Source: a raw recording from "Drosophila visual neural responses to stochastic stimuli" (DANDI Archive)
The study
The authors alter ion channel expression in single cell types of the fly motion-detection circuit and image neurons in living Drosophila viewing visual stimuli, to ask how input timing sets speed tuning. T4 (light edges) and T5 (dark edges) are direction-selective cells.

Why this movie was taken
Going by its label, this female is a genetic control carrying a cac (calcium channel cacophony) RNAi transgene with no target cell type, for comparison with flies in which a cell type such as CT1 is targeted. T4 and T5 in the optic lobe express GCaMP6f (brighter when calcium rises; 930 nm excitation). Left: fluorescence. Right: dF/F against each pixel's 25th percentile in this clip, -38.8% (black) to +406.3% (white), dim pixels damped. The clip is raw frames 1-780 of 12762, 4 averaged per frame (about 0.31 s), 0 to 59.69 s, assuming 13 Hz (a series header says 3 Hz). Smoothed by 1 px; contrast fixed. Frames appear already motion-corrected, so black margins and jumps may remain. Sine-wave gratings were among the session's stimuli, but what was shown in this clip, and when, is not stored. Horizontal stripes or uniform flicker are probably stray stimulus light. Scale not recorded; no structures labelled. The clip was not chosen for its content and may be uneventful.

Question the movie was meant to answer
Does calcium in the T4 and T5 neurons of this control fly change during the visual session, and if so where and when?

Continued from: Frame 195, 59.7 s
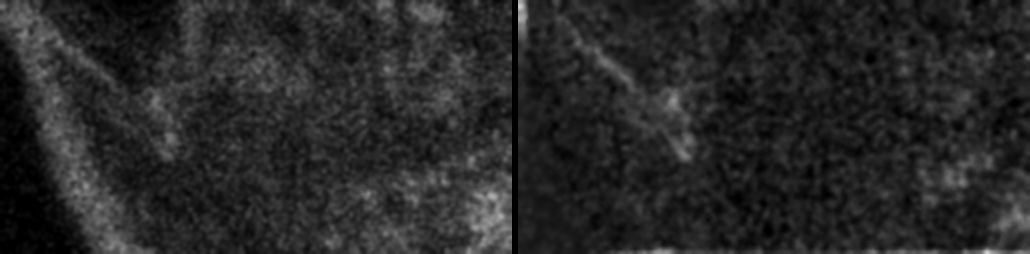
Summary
T4 and T5 neurons compare delayed signals from neighbouring points in visual space. In other work, motion in a cell's preferred direction depolarises it, opens calcium channels and raises GCaMP6f signal. Here the neurons stayed near rest until about 8 s, when far-edge patches rose weakly. Four ordered sweeps followed, roughly 11–12 s apart. At 11.1–13.8 s calcium ran down the margin band and inner track together, then out to the far edge. At 22.8–25.2 s it took the same inner route almost without the band. At 33–36 s it ran the opposite way, in both band and track. At 45.5–47.7 s it ran that reversed way along the track, with the band at rest. A fifth, less orderly response began at the far edge at 56.9 s, ran weakly up the band at 58.2–59.1 s and ended with a lit process and forked ending. Sites in the sweeps lost most of their signal within about 0.6–0.9 s. Between sweeps, a deep patch (15.4–20 s) and far-edge neurites stayed active for seconds, and the band rose weakly at 28–31 s.

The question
Yes: calcium changes clearly, and the movie shows where and when, but only partly by anatomy. The strongest evidence is the four sequences, with rises of 100–300% against a near-silent field at 4–8 s and 53.8–56.6 s. Small tissue shifts affect rims and edge clumps but cannot make neurites light in order. The timing is probably set by the visual session: three controls of the same dataset are active at similar times (near 12, 23–25, 34, 46 and 58 s), as is a fly with cac RNAi in CT1. The movie cannot show which stimulus drove the responses, prove which cell type responds, identify layers, or reveal any RNAi effect from single flies.

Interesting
First, the inner track is crossed twice in one order and then twice in the other. Motion reversing over one retinotopic map, recruiting T4/T5 cells with different preferred directions, would do this. The order is certain, the cause is not. Stimulus-locked repeats with each site's direction tuning would test it.

Second, the margin band takes part in alternate sweeps: strongly at 12 and 35 s, weakly at 58.5 s, hardly at 24 or 47 s. In another control with a similar band, it also responds near 12.6 and 34.8 s and not at 22–24 or 46 s. T4 dendrites lie in medulla layer M10 and send axons through the chiasm to the lobula plate, whereas T5 dendrites lie in the lobula (PMC6797552). The band could therefore be T4 dendrites, the lit processes T4 axons, and the band-free sweeps T5 driven by dark edges. I am moderately confident; light and dark edges shown separately, or GCaMP in T4 alone, would test it.

Third, some neurites stay active for seconds between sweeps (the deep patch, and the far edge at 21.5–26 s and 33–39 s), although sweep transients clear within a second. Sustained or repeated input is likelier than slow clearance, but this is tentative. Voltage imaging, or comparing darkness with brief flashes at those receptive fields, would separate drive, spontaneous activity and calcium handling.

